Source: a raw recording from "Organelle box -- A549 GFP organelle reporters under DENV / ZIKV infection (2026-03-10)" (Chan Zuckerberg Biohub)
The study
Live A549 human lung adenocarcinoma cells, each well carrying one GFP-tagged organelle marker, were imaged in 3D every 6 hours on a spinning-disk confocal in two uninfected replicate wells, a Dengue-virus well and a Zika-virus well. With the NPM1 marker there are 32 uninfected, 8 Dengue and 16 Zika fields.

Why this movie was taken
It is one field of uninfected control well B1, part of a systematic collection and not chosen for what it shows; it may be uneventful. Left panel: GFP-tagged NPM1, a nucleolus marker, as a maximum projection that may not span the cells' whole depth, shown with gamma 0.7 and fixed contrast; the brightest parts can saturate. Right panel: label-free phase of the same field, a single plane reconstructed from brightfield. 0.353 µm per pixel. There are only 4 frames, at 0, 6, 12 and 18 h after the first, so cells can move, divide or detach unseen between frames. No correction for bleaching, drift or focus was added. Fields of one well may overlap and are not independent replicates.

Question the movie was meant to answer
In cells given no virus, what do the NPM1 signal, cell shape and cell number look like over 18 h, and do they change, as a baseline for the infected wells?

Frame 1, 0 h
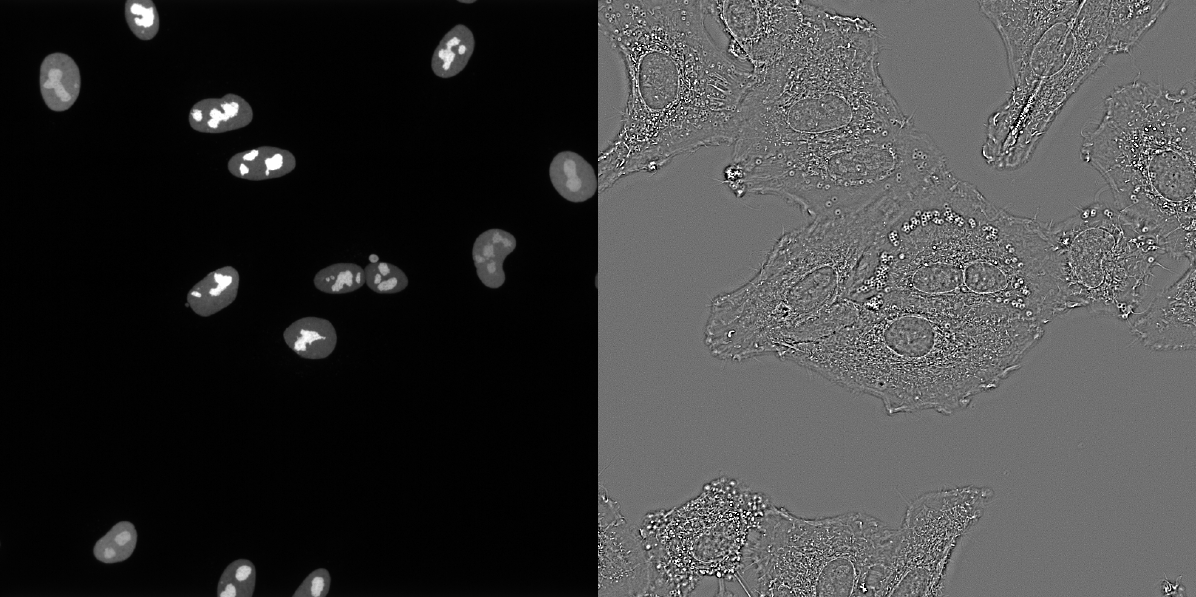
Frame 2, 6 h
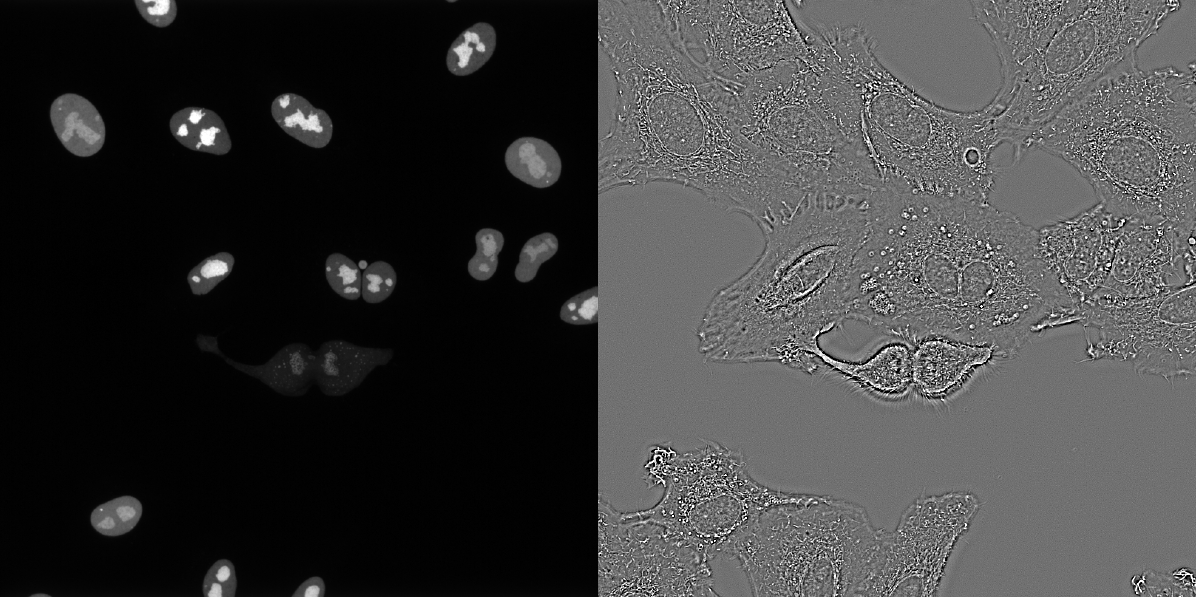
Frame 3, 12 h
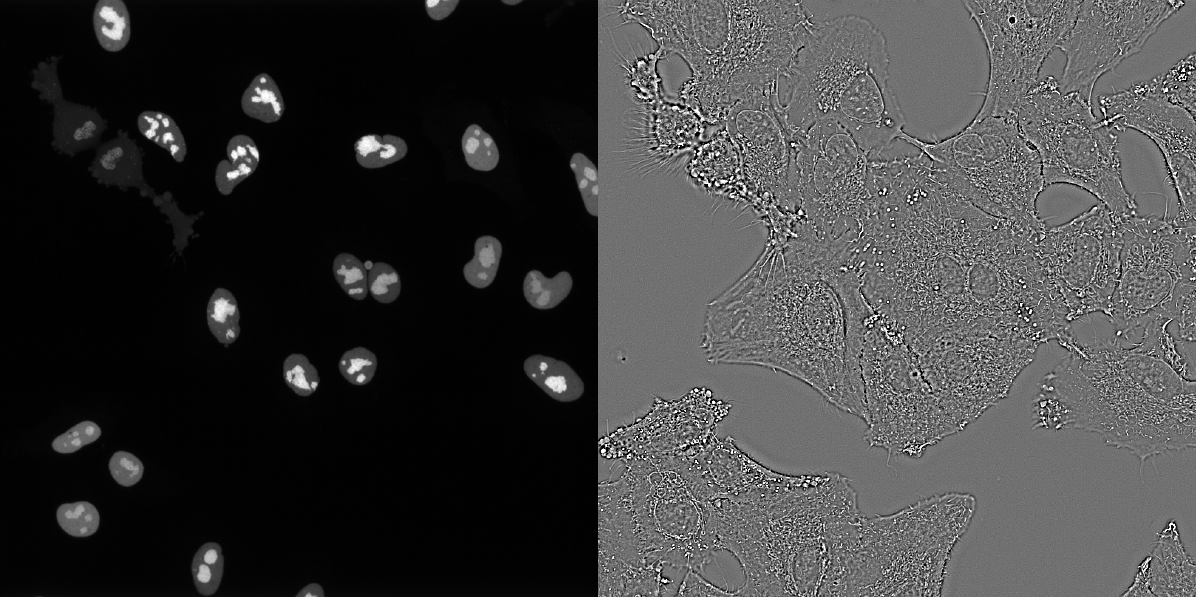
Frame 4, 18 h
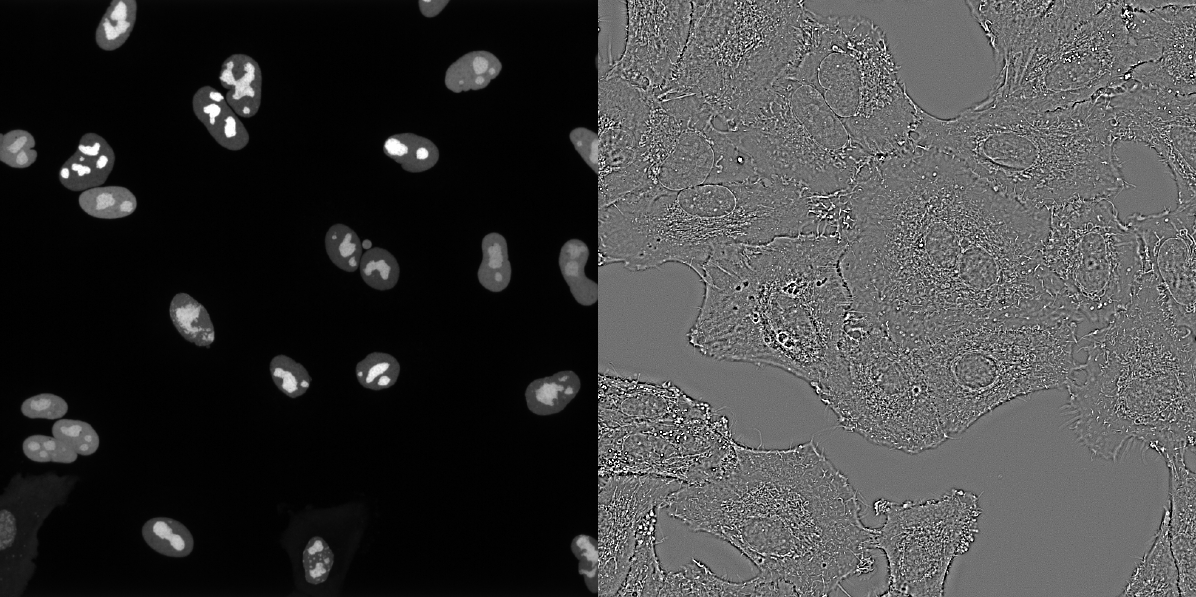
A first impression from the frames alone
Two NPM1 partitioning states: weak nucleoli with strong nucleoplasm versus bright nucleoli with weak nucleoplasm, apparently inherited. Seen: nuclei do not simply scale from dim to bright. The upper-left nucleus has weaker nucleoli but stronger nucleoplasmic NPM1 than its bright-nucleolus neighbours at 6 h, and the two types still lie side by side at 18 h, after that cell's presumed division. Inference: a difference in tag expression alone should raise both pools or leave the nucleoplasm buffered, not move them in opposite directions. This suggests a lineage-stable difference in partitioning, for example in rRNA scaffold supply, the ratio of tagged to untagged NPM1 within pentamers, NPM1 phosphorylation, or clonal genetic variation in A549. The notes treated it mainly as inherited expression level.

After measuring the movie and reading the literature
Two stable NPM1 distribution types in one culture
In uninfected cultures of this reporter line, NPM1-GFP is about twice as bright in the nucleolus as in the rest of the nucleus in some cells (19 of 75 at 18 h) and about five times as bright in most (53 of 75), and 12 of 12 readable presumed divisions gave two daughters of the mother's type; a mixed reporter line is the likeliest cause, but this was not tested.

NPM1 sits mainly in the nucleolus, with a dimmer pool in the nucleoplasm. The first reader saw that some uninfected A549 nuclei have weaker nucleoli yet a stronger nucleoplasm than their neighbours. This is confirmed; its cause is not tested, because genotype, antibody, second marker and raw 3D stacks are unavailable.

In the main movie the nucleolus-to-nucleoplasm ratio forms two groups, near 1.9 (23) and 4.9 (42 of 65 nucleus-frames), with none between 2.5 and 3.5. Counting each nucleus once in four control fields at 18 h gives 19 low, 3 intermediate and 53 high of 75, so the gap is thin but not empty. Low nuclei have 1.7 times the nucleoplasmic and 0.64 times the nucleolar signal of high nuclei, at equal nuclear area. The split survives removal of saturated nuclei, and summed signal then matches. Maximum projection prevents true concentrations from being read, but would hardly make two types side by side.

The type persists. Of 122 six-hour links, 118 keep class, though only 20 are low-to-low; three exceptions look like mislinks and one is a Zika-well nucleus losing nucleolar structure. A class-blind search for divisions gave 15 candidates, of which eight were readable and all eight concordant. Four more, read by hand in the main movie, also agree. That is 12 of 12, with only four low mothers. One unreadable candidate would be discordant if it were a division, but both nuclei are larger than the supposed mother. Inheritance is thus likely but inferred.

The reader argued that expression should move both pools together. That holds within low cells and within high cells of the main movie, but not among high cells of two other controls.

All five other movies contain low nuclei, in control, Dengue and Zika wells, but one control has essentially a single one. The best explanation, about 60%, is a reporter line mixed for tagged alleles or for the tagged share of NPM1 pentamers. Known work shows that losing the pentamer domain makes NPM1 diffuse while other nucleolar proteins stay, and that imprecise tagging is frequent. Against a pure tag effect, low nucleoli also have somewhat lower phase contrast, significant in one of three tested controls. Real differences in native NPM1 remain at about 20%.

The record says nothing of line construction, and limited searches found no report of this pattern. Its use is practical: NPM1 release in infected wells should be compared within type.

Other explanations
1. Biological sublines in which native NPM1 also partitions differently (rRNA output, phosphorylation, A549 copy number or mutation): about 0.2. For: same persistence data; lower phase contrast in low nucleoli (one of three tests significant). Against: both types divide (4 low and 8 high mothers) and have equal nuclear area. Not excluded by any test here.
2. More total NPM1 (tagged plus untagged) overfilling the nucleolus: about 0.1. For: modelled mean nuclear concentration is 0.97-1.56 times the high class depending on nucleolar volume fraction; the nucleolar area fraction is smaller in low nuclei (0.30 vs 0.37). Against: in the control low classes both pools rise in proportion. Untagged NPM1 cannot be seen.
3. Nucleolar stress release: about 0.05. Same direction as known stress (PMC13663732). Against: low cells divide and daughters stay low; the one clear nucleolar break-up (ZIKV_7) looks different.
4. Cell-cycle stage, thickness, focus, gamma, saturation: about 0.03. Early G1 does lower R (no. 7) and explains some intermediates, but not low cells followed for 18 h.

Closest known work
Nearest opened: PMC4786410. Same: the NPM1 molecule sets its nucleolar partition, and loss of the pentamer domain makes tagged NPM1 diffuse while other nucleolar proteins stay put. Differs: engineered mutants in Npm1-null cells. Left as new: two coexisting, persistent partition types in one A549 NPM1-GFP reporter culture.
PMC13663732 (opened in part): tyrosine-phosphorylated NPM1 is mainly nucleoplasmic; UV shifts NPM1. Same direction; stress-induced, not a persistent type.
PMC12075812 (opened in part): imprecise knock-in products are frequent in CRISPR tagging, yet most tagged cells showed the expected localisation. Supports mixed alleles as possible; does not treat NPM1 or two types in the passages read.
PMC5133708, PMC5827731, PMC6265330 (not opened, abstracts): NPM1 stress release and phase-separation modes.
NPM1 partition changing with expression is recalled from memory only; searches did not return that paper.

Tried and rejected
Could display or projection create it? Gamma and contrast are fixed for all and were undone; the split survives removal of saturated nuclei. Maximum projection hides thickness and can inflate nucleoplasm with out-of-plane light, so absolute R and summed signal are not true concentrations; it is unlikely to give two types side by side at equal area, but only raw 3D stacks could settle the sizes of the shifts.
Segmentation: a ratio of 90th to 20th percentile needs no nucleolar threshold: 95th percentile of low is 2.27, 5th percentile of high is 3.41, though the extremes overlap (2.48 vs 2.36).
Mitotic cytoplasmic foci as a second phenotype: 13.5 high vs 12.8 low per 1000 px, one pair each; dropped.
Class switching: four candidates, none a clean healthy switch.
Dimmer DENV_14 frame at 6 h: both types still visible.
The reader's claim that expression always moves both pools together: fails among high cells of two controls.
Limits: BIC and p values treat repeated frames of one nucleus as separate; division readings are mine, partly not class-blind, across 6-h gaps; fields may overlap.

